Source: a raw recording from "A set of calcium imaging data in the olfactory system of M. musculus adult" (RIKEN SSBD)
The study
In vivo two-photon GCaMP imaging of the adult mouse olfactory system: sensory neuron cell bodies, their axon terminals in olfactory bulb glomeruli, and mitral/tufted cell dendrites and cell bodies. The collection compares activity during nasal airflow (natural breathing, artificial sniffing or continuous flow) and during odors at several dilutions.

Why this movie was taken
It is trial 1 at airflow rate 50 (probably mL/min) in field posterior4, one of repeated trials at rates including 50, 100 and 200. It shows mitral/tufted cell dendrites in olfactory bulb glomeruli; the GCaMP variant is not recorded. Both panels show the same 509 x 509 µm field (1.99 µm per pixel). Left: fluorescence in gray, fixed contrast, lightly smoothed. Right: dF/F against the 0-9 s mean, 4 µm blur, detector offset not subtracted; black no change, red +30%, yellow +80%, white +150% or more, blue -25%, cyan -50%. 104 frames, 0.429 s apart, 3-frame running mean, 0.0 to 44.2 s of a 45 s recording. Stimulus times are not recorded; an onset near 13 s is only inferred from sampled trials of the series, and the offset is unknown. No motion or bleaching correction. Sniffs are not resolved; fast flicker or banding may be aliasing.

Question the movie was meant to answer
Does calcium signal in the mitral/tufted dendrites change during nasal airflow at this rate, and if so where, when and in which direction?

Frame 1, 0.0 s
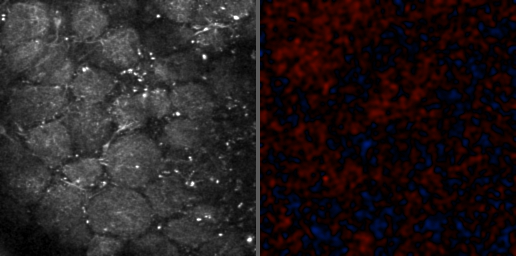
Each rounded territory here is a glomerulus, where olfactory sensory axons that share one receptor type contact the apical dendritic tufts of mitral and tufted cells. GCaMP in those tufts reports calcium entering through synaptic receptors and voltage-gated channels, so it follows dendritic excitation and back-propagating spikes. More than twenty glomeruli are packed together, the larger ones roughly 100 µm across and filled with fine, unresolved neuropil. Labelled processes run through the narrow gaps between them, probably dendritic shafts, and a small teardrop-shaped profile with a stalk may be a superficial tufted cell. The scattered bright puncta could be dendrite cross-sections or autofluorescent granules.

In other work, many olfactory sensory neurons respond to the mechanical force of airflow as well as to odor. Glomerular interneurons, such as periglomerular and short-axon cells, can turn that drive into either excitation or inhibition of mitral/tufted cells. The experiment asks which outcome each glomerulus shows.

For now the tufts are near their resting calcium level. Changes are weak and grainy, with slight elevation spread over a cluster of neighbouring glomeruli and no single glomerulus standing out. That elevation may be spontaneous or breathing-linked activity, or slow drift, since this frame belongs to its own baseline.

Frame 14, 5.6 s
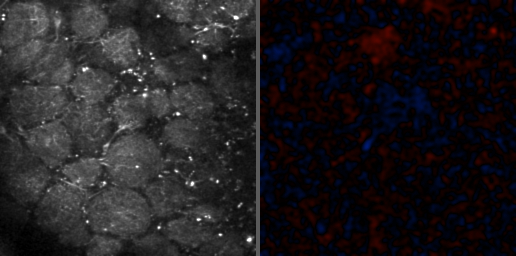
Before the inferred airflow onset, individual glomeruli are already changing their calcium independently, so the resting tufts are not silent. The elevation shared by many glomeruli was gone by 0.9 s, too brief for the slow drift I suggested, though a start-of-recording effect remains possible.

One upper glomerulus sat below its baseline mean until about 2.6 s, passed through it near 3.9 s, and was clearly above it at 4.7 and 5.6 s. The change fills the whole territory and stops at its border, as expected if tufts sharing one receptor input are driven together, probably by spontaneous or breathing-linked input. A central glomerulus did the reverse, slightly raised at 1.7-2.6 s and lowered by 4.7 s. The process at its edge brightened at 2.6 s and dimmed with it, so it is probably a dendrite or tufted cell serving that glomerulus, although slight movement could contribute. One opposed swing does not demonstrate inhibition between the two.

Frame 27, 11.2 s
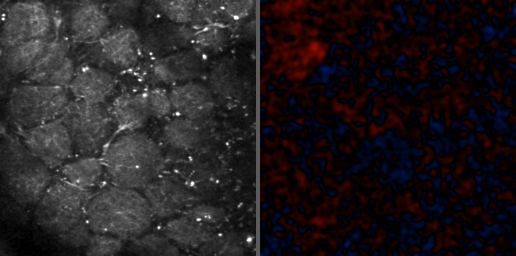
The mitral/tufted tufts are still driven by brief, shifting activity, and no lasting change marks an airflow response yet. The upper glomerulus that was raised at 5.6 s was back near baseline by 6.4 s and slightly below it at 8.6 s, so its tufts were only transiently excited. After a quiet moment at 7.3 s, calcium rose by 8.6 s in several separate glomeruli. By 9.4 s a weak rise covered much of the left half of the field, then faded over the next second or two.

Now the elevation is concentrated in an upper-left glomerulus, while the large central glomerulus is slightly lowered. Shared input, such as breathing-linked drive or centrifugal modulation, could raise many glomeruli together, with local inhibition and differing sensory input making them diverge. The paired rise and fall at the upper-left glomerulus's edge could also reflect slight tissue movement. All this precedes the inferred onset near 13 s, so it sets the background a flow response must exceed.

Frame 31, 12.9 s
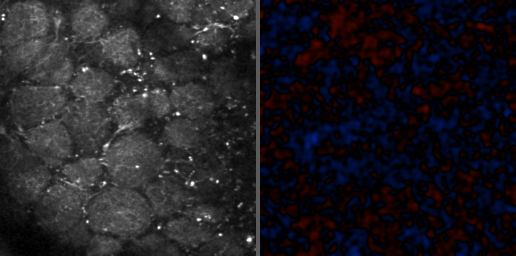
Excitation passes from one set of glomeruli to another, still with no lasting airflow response. Calcium in the upper-left tufts fell from 11.2 s and was largely back to baseline by 12.4 s. Two neighbouring upper glomeruli rose together by 12.0 s, stayed raised at 12.4 s and were fading at 12.9 s. Their rise fills whole territories, so it probably reflects separately timed receptor input or local disinhibition; nothing shows activity spreading from one glomerulus to the next. A thin raised rim beside a lowered strip remains at the upper-left border, consistent with slight movement there.

By 12.9 s calcium is weakly lowered across several middle glomeruli, most clearly in one at middle left. Less excitation or more interneuron inhibition could cause this, but it is too small and too new to call an airflow effect.

The swollen end of the process beside the large central glomerulus rose by about 10% at 12.0-12.4 s, while the small central glomerulus, whose swing it followed near 2.6 s, barely changed. That leaves its link to those small central tufts open.

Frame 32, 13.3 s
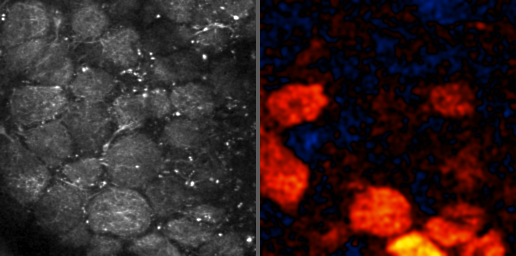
Airflow has probably now reached the nose: within one frame, the mitral/tufted tufts of a specific subset of glomeruli switch to strong excitation, far above the earlier background. Calcium rises by roughly 30-50% in two glomeruli along the left side, the large lower-middle one and a lower-right group, more weakly in one at right, and by about 80% in one at the bottom edge. The raw fluorescence brightens too, and each rise fills its territory and stops at the border, so tissue movement cannot explain it. The running mean blunts the onset, so the true rise may be steeper.

Near-simultaneous starts in separated glomeruli suggest a common stimulus driving their receptor-specific sensory axons, by mechanical force or trace odor. The large central glomerulus barely changes, so input or local inhibition must differ between glomeruli. The middle-left glomerulus stays slightly lowered between two excited ones; because its dip was visible at 12.9 s, lateral inhibition from them is unproven.

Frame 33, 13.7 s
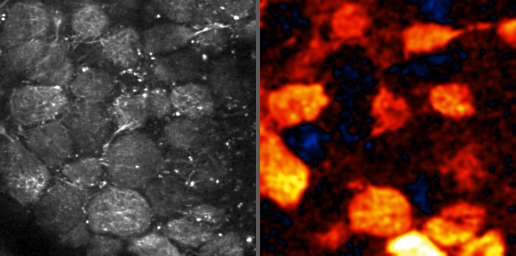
The airflow response is recruiting more glomeruli, while the earliest ones have probably already made most of their jump. Calcium in the tufts excited at 13.3 s reads roughly 50-80% now, and about 150% at the bottom edge, but in the upper left-side glomerulus the two frames add nearly equal steps, as one abrupt jump would through the running mean. Four further territories join them: two upper glomeruli, one at the upper-right border and a small one just above the large central glomerulus. Later onset could reflect weaker or slower sensory drive, or excitation building through tufted-cell circuits. For the upper glomeruli, line-by-line scanning could create the lag. The small central one lies level with glomeruli already active at 13.3 s, so its delay is more likely real.

Its rise tapers into the process beside the large central glomerulus, which also brightens, so that process probably belongs to a cell with its tuft in the small glomerulus, as does a similar strand leaving the upper-right one.

The large central glomerulus remains near baseline. The middle-left glomerulus stays lowered without a clear deepening, so flow-evoked inhibition there is still unproven.

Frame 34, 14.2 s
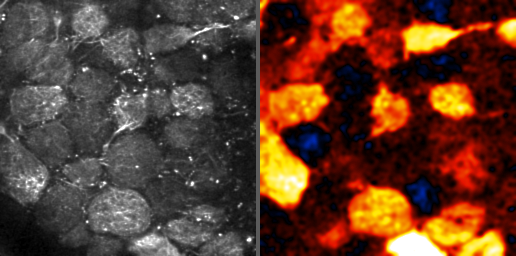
The airflow response is still building in the late-recruited mitral/tufted tufts, while several early ones have probably peaked. Calcium in the small central glomerulus and the leftmost upper one climbs from about 30-50% to roughly 60-80%, and in the upper-right tuft and its neighbour at the border to about 100%. The early left-side and large lower-middle glomeruli rise more modestly, except the lower-left one, now near 100%. Much of the modest gain may come from the running mean: the underlying signal appears already to be falling in the lower-middle and lower-right tufts, through adaptation or interneuron inhibition.

Weaker tufts are also joining: an upper glomerulus beside those already active reaches about 20-30%, and a diffuse rise strengthens across the upper-left group. Its unclear borders could mean weak input or scattered light.

A dim glomerulus between the large lower-middle glomerulus and the lower-right group drops further as they brighten, making it a candidate for flow-evoked inhibition. The middle-left dip does not clearly deepen despite stronger excitation around it, which gives no support to graded inhibition from those neighbours.

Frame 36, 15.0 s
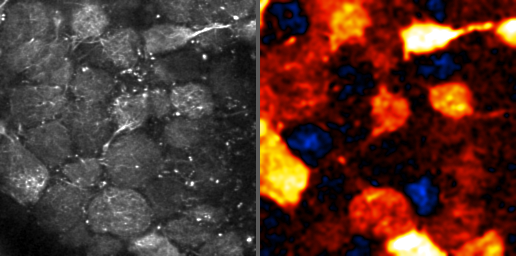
The airflow response is splitting into transient and longer-lasting components. Between 14.2 and 15.0 s, calcium in the upper of the two early left-side glomeruli falls from about 70% to roughly 20%. The large lower-middle one drops to about 35%, and the lower-right group also fades. Spiking in these tufts has probably dropped sharply, through receptor adaptation or interneuron inhibition. Early onset does not dictate this, because the lower-left and bottom-edge glomeruli also began early yet remain strongly raised.

The upper-right tuft and its strand climb further, to about 150%, so a uniform end of the stimulus is unlikely. The small central and right-hand glomeruli decline only slightly. Within the lower-middle glomerulus a short streak stays above its surroundings, probably one dendrite with slower decay or continued firing.

The middle-left dip now widens and deepens, strengthening the case for flow-evoked suppression there, as does the persistent lower patch. Both outlast their neighbours' peak, which fits slow or lasting inhibition, though reduced sensory input remains possible.

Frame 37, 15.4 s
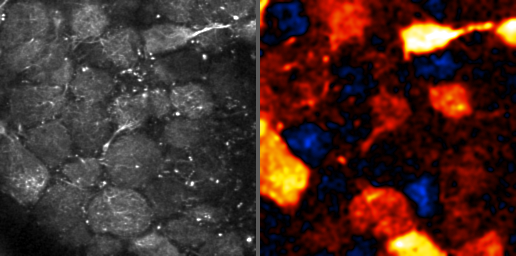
The transient part of the airflow response is now ending in the late-recruited mitral/tufted tufts. Calcium in the small central glomerulus falls from about 40-50% to 20-25%, and in the upper one from about 60% to 30%. Such halving within one frame suggests their spiking has largely stopped, through receptor adaptation or interneuron inhibition. The bottom-edge and right-hand glomeruli are also falling, while the large lower-middle one has levelled off near 30-35%, perhaps on weak continuing drive. The upper-right tuft, with its strand, nearly holds and the lower-left glomerulus falls only slowly, so the stimulus has probably not simply ended.

As the small central tuft dims, the part of its process nearest to it dims too, but the swollen far end brightens, from about 6% to 20%. Calcium there may rise and clear more slowly than in fine tuft branches, or that compartment may still carry spikes, though slight movement of this bright structure could contribute. Fine strands likewise emerge as the upper-left diffuse rise fades.

The middle-left and lower suppressed patches persist, so that suppression outlasts much of the surrounding excitation.

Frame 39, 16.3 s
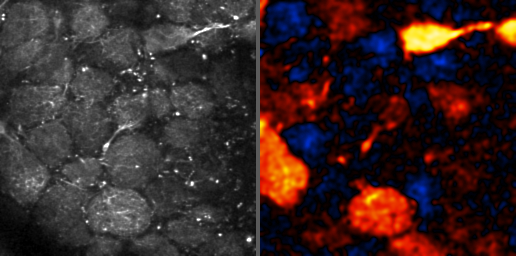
The mitral/tufted response is narrowing to a few persistently driven glomeruli while suppression spreads among others. Calcium at the bottom edge collapses to about 25-30% and the right-hand tuft roughly halves. The lower-left and upper-right tufts decline more slowly, and the upper-right one remains near 100%. The large lower-middle glomerulus instead climbs again, from about 35% to 45%, so its tufts are probably being re-excited during continuing airflow, and its earlier fall was not final adaptation.

The upper glomerulus beside the upper-right tuft, weakly excited at 14.2-15.0 s, now falls clearly below baseline, so the same tufts are first driven and then suppressed. The upper-left corner and a small territory beside the right-hand tuft also darken. Interneuron inhibition, reduced sensory input or lowered spontaneous firing could explain this. The lower patch instead recovers slightly as the bottom-edge tufts quieten, which is compatible with inhibition linked to their activity.

The swollen far end of the small central tuft's process brightens to about 40-50% as that tuft fades. It may be a tufted-cell body with slower calcium, though movement remains possible.

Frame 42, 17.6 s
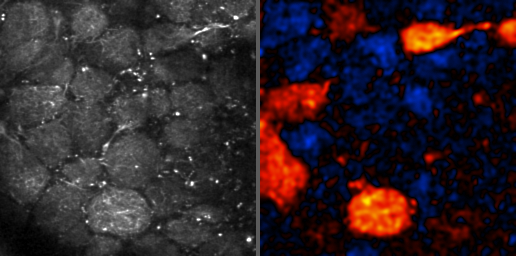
The remaining airflow response is now carried by a few glomeruli with different time courses, and two left-side and lower-middle ones show a second wave. Calcium in the upper of the two early left-side glomeruli, at its low of about 12% near 15.9 s, partly refills its territory to about 20% by 17.2 s and holds; the large lower-middle one rises to nearly 50% and plateaus. The same dip and second rise occur at these times in three repeats at this flow rate, so the mitral/tufted cells probably resume firing during sustained airflow rather than on a chance breath, and their earlier fall was not lasting receptor adaptation. The upper-right tuft meanwhile declines gradually to about 50-55%, and the right-hand, small central and bottom-edge tufts reach or approach baseline.

The swollen end of the central process now fades in place, nearly two seconds after its tuft peaked, favouring slow calcium clearance over movement.

A small glomerulus between the central and right-hand tufts drops clearly by 16.7 s and stays low, while weak lowering spreads across the upper field, through inhibition or lost spontaneous drive. The lower patch keeps recovering although the lower-middle tufts stay active, so those are unlikely to be its inhibitory source.

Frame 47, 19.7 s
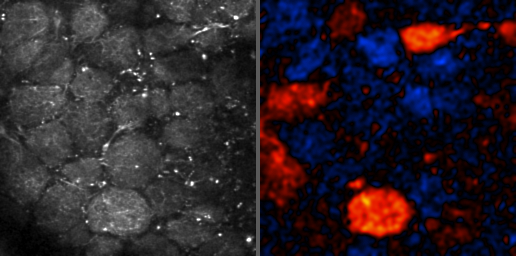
The airflow response is now waning slowly in the few mitral/tufted tufts that still carry it. From 17.6 to 19.7 s, calcium falls from about 65% to 45% in the upper-right tuft and from about 40% to 25% in the lower-left glomerulus. The upper left-side glomerulus fades less, and the large lower-middle one only slips from about 50% to just above 40%. This is far slower than the one-frame halving at 15.4 s, so these cells are probably still firing at a declining rate, through gradual adaptation or growing inhibition. No abrupt shared fall marks the end of flow.

The suppressed territories diverge. The middle-left glomerulus partly recovers as the lower-left one fades, which is compatible with inhibition linked to it, though its dip began before that neighbour's response. Two upper territories flanking the upper-right tuft instead deepen slightly while it declines. Opposite trends argue against uniform drift or bleaching, so local inhibition or lost sensory input remains more likely.

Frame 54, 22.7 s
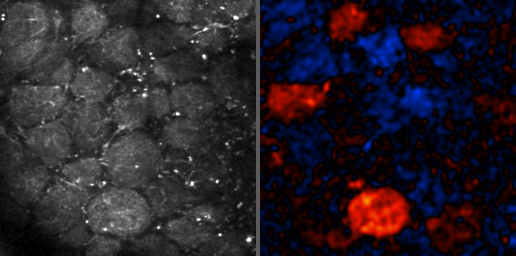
The airflow response keeps dwindling in some mitral/tufted tufts while others hold or are weakly re-excited, so the decline is specific to each glomerulus. Calcium in the upper-right tuft falls from about 45% to 30% by 20.6 s, then more slowly to about 20%, and its strand fades too. The lower-left glomerulus nearly reaches baseline. The large lower-middle and upper left-side glomeruli, however, stay near 40% and 25-30%, so their cells probably still receive sensory drive. An upper glomerulus strengthens slightly and the lower-right group regains a weak rise from 21.9 s, perhaps through breath-linked input or disinhibition.

The small central tuft and its process, excited earlier, now dip slightly below baseline, probably because interneuron inhibition or lost input reduces their resting activity. The territory below the upper-right tuft recovers as that tuft quietens, but the one on its other flank stays suppressed, so that tuft's activity alone cannot explain both.

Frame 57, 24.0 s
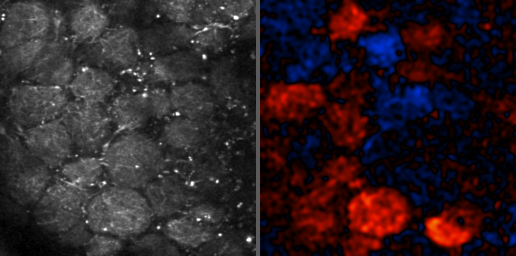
A new wave of excitation is recruiting mitral/tufted tufts, so the response is no longer simply waning. Calcium in the lower-right group, weakly raised until 23.2 s, climbs by 23.6 s and reaches roughly 40-50% in the most active part of one compact glomerulus at 24.0 s, while the adjoining part of the group lags. That glomerulus also brightens in raw fluorescence, so its cells have probably resumed bursting. A weaker rise spreads from 23.6 s through several middle and lower-left glomeruli, and the middle-left dip largely disappears.

The timing points to the end of airflow. The wave starts at 23.6-24.0 s, about 10 s after onset, in three repeats at this rate and in one trial at the higher rate, where two strongly driven glomeruli also lose their calcium from the same moment. Release from flow-evoked inhibition is a likely cause; in other work some juxtaglomerular neurons respond to odor offset [PMC3578271]. The large lower-middle glomerulus, its drive waning, continues to fall.

The upper territory flanking the upper-right tuft stays lowered, as do the small central tuft and its neighbour. The formerly suppressed territory below the upper-right tuft instead reaches baseline or just above, so release is local and uneven.

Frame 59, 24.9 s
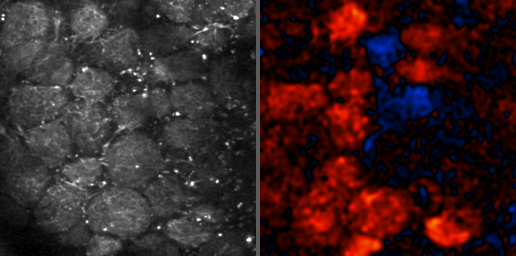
The second wave of excitation now spreads through many mitral/tufted tufts while a few stay suppressed. Between 24.0 and 24.9 s, calcium climbs steadily in two adjoining middle glomeruli, in lower-left ones beside the glomerulus that answered early, and in the territory below the upper-right tuft, mostly to 20-40%. A bottom-edge glomerulus next to the early bursting one rises to about 40-50%, while the early one stays silent, so the wave engages different cells from the onset response. Lowering across the upper left largely disappears. The wave's fixed delay of about 10 s after onset, shared with the repeats, fits an offset response, through release from inhibition or rebound firing.

The wave is not uniform: the lower-right glomerulus holds near 40-50%, and the large lower-middle one keeps slipping, as expected if its flow-driven input is ending.

The suppressed upper territory and small central tuft do not join. The central tuft's process is lowered continuously with it, which strengthens the idea that they belong to the same cell. Local interneuron inhibition may persist around these tufts, or their receptor input may simply be absent.

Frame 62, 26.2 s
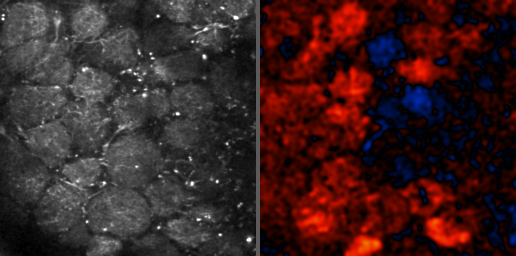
The glomeruli now divide into those losing drive and those released late. Calcium in the large lower-middle glomerulus, raised since airflow onset, has halved since 24 s, and the small central tuft's weak lowering fades, while the newly excited lower-left, bottom-edge and lower-right glomeruli stay near 25-45%. Loss of flow-driven input in the first set together with rebound in the second fits an ended stimulus, though adaptation or interneuron inhibition could also silence the lower-middle cells.

The dim lower glomerulus, suppressed during the early response, instead rises to about 15-20% as its lower-middle neighbour quietens. Release from inhibition by that neighbour would fit, but its earlier recovery occurred while that neighbour was active, so separate input is equally plausible.

From about 25 s the stalk of the upper-left teardrop-shaped profile, and a band continuing from it, brighten. That band was lowered by about 10% since 17 s and shows the same dip and return in the repeats, so calcium in tufted-cell dendrites is the likelier cause, with focus a smaller possibility. The small glomerulus beside the small central tuft and the upper territory stay suppressed.

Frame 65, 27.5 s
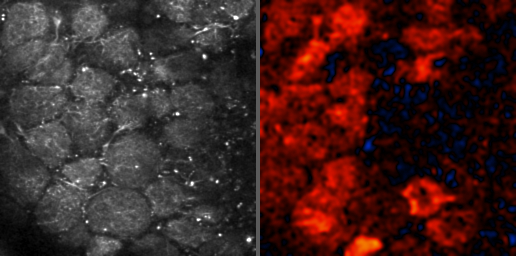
Suppression is lifting from several mitral/tufted tufts while the second wave shifts between neighbours. Calcium in the lowered upper territory and in the small glomerulus beside the small central tuft returns most of the way to baseline by 27.5 s, without overshoot. Waning interneuron inhibition or returning resting drive would fit. The small central tuft recovers too, but the swollen end of its process stays low. That is not a clear lag, because this structure has been flat near -15% since about 22 s and its baseline includes a brief rise near 2.6 s.

The lower-right glomerulus fades as the dim glomerulus just above it, suppressed early in the flow response, climbs to about 30-40%, mainly around its rim. Its active dendrites may occupy only part of the glomerulus, or input may be uneven. The large lower-middle tufts sink further, while bottom-edge and lower-left ones hold.

The upper-left band strengthens together with its stalk. The field as a whole has not shifted further, and the rise recurs in repeats, so dendritic calcium is the likelier source, although a slight focus change could add to it.

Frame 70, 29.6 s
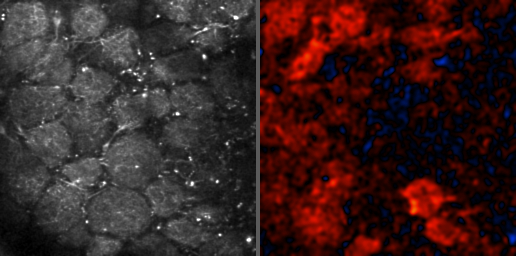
The second wave is subsiding across most mitral/tufted tufts, leaving the lower-right pair as the main active site. Calcium in the middle glomeruli falls first, to roughly 15-20% by 28.8 s. The bottom-edge and lower-left tufts follow gradually to about 15-25%, and those below the upper-right tuft to nearer 10%. This staggered decline suggests that the drive released at 23.6 s is weakening while each glomerulus sets its own decay. In the lower-right pair, the upper member's rim-weighted rise fills inward and holds near 30%, while the lower one regains about 20-25%. Dendrites across both are probably still receiving input, and the earlier rim pattern was not a fixed division.

The recovery at 27.5 s is largely holding. The upper territory rises to about 10% above baseline at 28.7-29.2 s, so its tufts are excitable again. The small central tuft and its neighbour stay within a few percent of baseline, no larger than their fluctuations before flow, so renewed inhibition is not shown. The upper-left band and its stalk peak near 28.3 s and then ease, as fading dendritic calcium would, although the area beside it is slightly lowered and movement may contribute.

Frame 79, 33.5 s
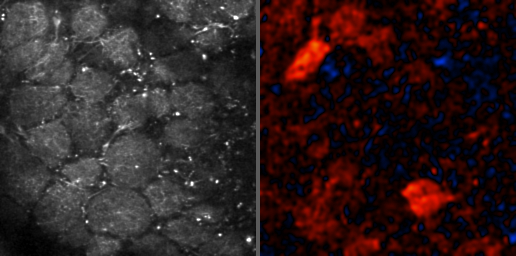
The second wave has largely run out, leaving one lower-right glomerulus whose mitral/tufted tufts still carry a strong calcium rise. The lower-right pair separates: the lower member fades to near baseline by 33.5 s, while its upper neighbour, lowered early in the flow response, holds near 25-30%, probably through continued receptor-specific drive or lasting release from inhibition. The lower-left tufts decline gradually, and bottom-edge calcium lingers until about 31.8 s before falling. These endings are spread over seconds, so the tufts probably decay on their own circuit time courses.

Weaker activity still shifts between upper glomeruli: one peaks near 30.9 s and fades, then its neighbour rises briefly around 32.6 s, resembling the pre-flow background. The small glomerulus beside the small central tuft rises to about 4%, dips to about -5% at 31.8-32.6 s, then returns near baseline, no more than its fluctuation before flow.

The upper-left band climbs again from about 20% to 30% while the lowered area beside it deepens slightly. The whole field is displaced by less than 1 µm and steadily so, which leaves sustained dendritic calcium or a slight focus change as the possible sources.

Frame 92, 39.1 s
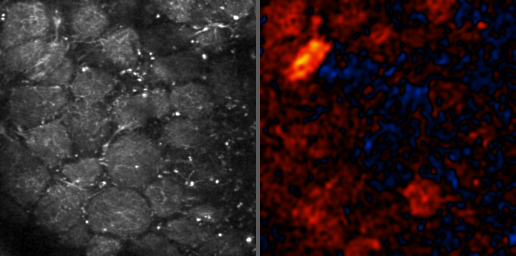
The mitral/tufted network has returned mostly to brief, local fluctuations, while the last strongly active tuft slowly loses its drive. Calcium in the remaining lower-right glomerulus falls gradually by about a third.

From 33.9 to 36.5 s, the middle-left glomerulus, the one suppressed during airflow, rises across its territory to just over 10%, then eases slightly. The lower-left glomerulus below it, strongly excited at onset, dips over the same period, most clearly in its lower part, and recovers by 37.8 s. The two thus again move in opposite directions, now with signs reversed from the flow period. That suits mutual inhibition, but opposite changes in sensory input could also produce it. The small glomerulus beside the small central tuft rises by about 8-13%, then falls below baseline by 39.1 s, so its cells remain excitable. The bottom-edge tufts also quieten and reactivate by 38.2 s.

The upper-left band climbs steadily and its filaments stand out as the lowered area beside it persists. Dendritic calcium and slow focus change are both possible; the field as a whole does not move further.

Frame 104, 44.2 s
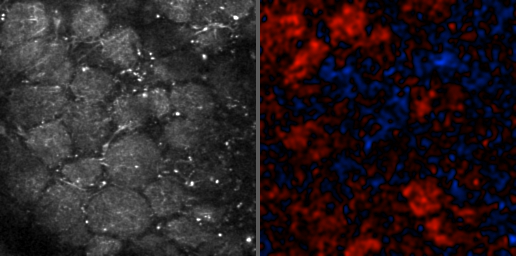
The mitral/tufted network ends the recording in shifting local activity. The small central tuft, suppressed during the flow period, rises by about 10-15% at 39.9-40.8 s, fades, and is below baseline by 44.2 s. Its process's swollen end peaks later, near 42.0-42.5 s, resembling the lag after the flow response. As that tuft drops, its small neighbour rises, perhaps through inhibition or separate input. One upper glomerulus is raised at 40.8-42.5 s, then its neighbour at 44.2 s. The upper member of the lower-right pair stays weakly raised, probably still driven.

The upper-left band loses more than half of its rise by 44.2 s, and its stalk dims with it, yet the lowered area beside it persists. Steady focus drift would not reverse like this, so dendritic calcium probably contributes much of the band's signal.

Overall, a probable airflow onset near 13.3 s excited specific glomeruli strongly, mostly transiently, and suppressed others weakly until about 23.6 s. A rebound then began in a different set of glomeruli. Because the repeats share both times, the second probably marks flow offset, although no stimulus record confirms it.

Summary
Sensory axons that share a receptor type excite mitral/tufted tufts within one glomerulus, while local interneurons can limit that excitation. GCaMP reports the resulting dendritic calcium. Before 13 s, weak activity shifted between glomeruli. At 13.3 s, probably airflow onset, separated glomeruli rose together, the earliest apparently within one frame, and more joined by 13.7-14.2 s. Many faded by 15-16.3 s, but the upper-right, left-side and large lower-middle tufts lasted longer, two of them with a second rise near 17 s. The large central glomerulus stayed near baseline, while several territories fell by roughly 10-20%.

A broader wave began at 23.6 s, about 10 s after onset, and subsided unevenly after 27 s. It raised mainly other glomeruli: its bottom-edge and lower-left peaks lie beside the early ones, and several formerly suppressed territories recovered or rose. Three repeats at this flow and one at the higher flow show this wave at the same time, so it probably marks flow offset.

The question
Yes, if the inferred onset is right. Calcium rises of roughly 30-150% fill separate left-side, upper, right, lower-middle, lower-right and bottom-edge glomeruli at 13.3-14.2 s, far above the pre-onset fluctuations. Raw fluorescence brightens too, and sub-micron movement cannot explain this. Most fade within three seconds; the 17.6 s frame shows the survivors.

Decreases are weaker but reproducible. The middle-left glomerulus, an upper one and the upper-left band are lowered during 18-22.5 s in all five trials checked, and recover over the next seconds. The upper one is excited first and then suppressed. Flow-linked suppression is therefore likely, though its mechanism is not shown. From 23.6 s a third pattern, excitation after flow, appears. Stimulus times remain unrecorded, and trace odor in the air is not excluded.

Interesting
1. The later wave favours different glomeruli. Several lowered or quiet at 13.7 s are raised at 26.2 s, including the dim lower glomerulus and the territory below the upper-right tuft. Release from interneuron inhibition or rebound firing could cause this; in other work short-axon cells release GABA and reach many glomeruli [PMC7304284], and some juxtaglomerular neurons respond to odor offset [PMC3578271]. I am fairly sure of the difference and its timing, unsure of the cause. Flows of varied duration, with the valve recorded and GABA receptors blocked, would test it.

2. The large lower-middle tufts fall by 15.0 s, then rise again and persist past 20 s, and do so in three repeats at this flow. Renewed sensory drive or changing inhibition could cause this. The time course is clear; its source is unknown. Imaging sensory terminals and tufts together, using filtered air, would separate these.

3. The swollen end of the small central tuft's process peaks almost two seconds after that tuft during the flow response, here and in the repeats, and again more weakly near 42 s. Slow cell-body calcium could explain it. Confidence is moderate, because the structure is small and bright. Single-cell filling and faster, motion-corrected imaging would test it.

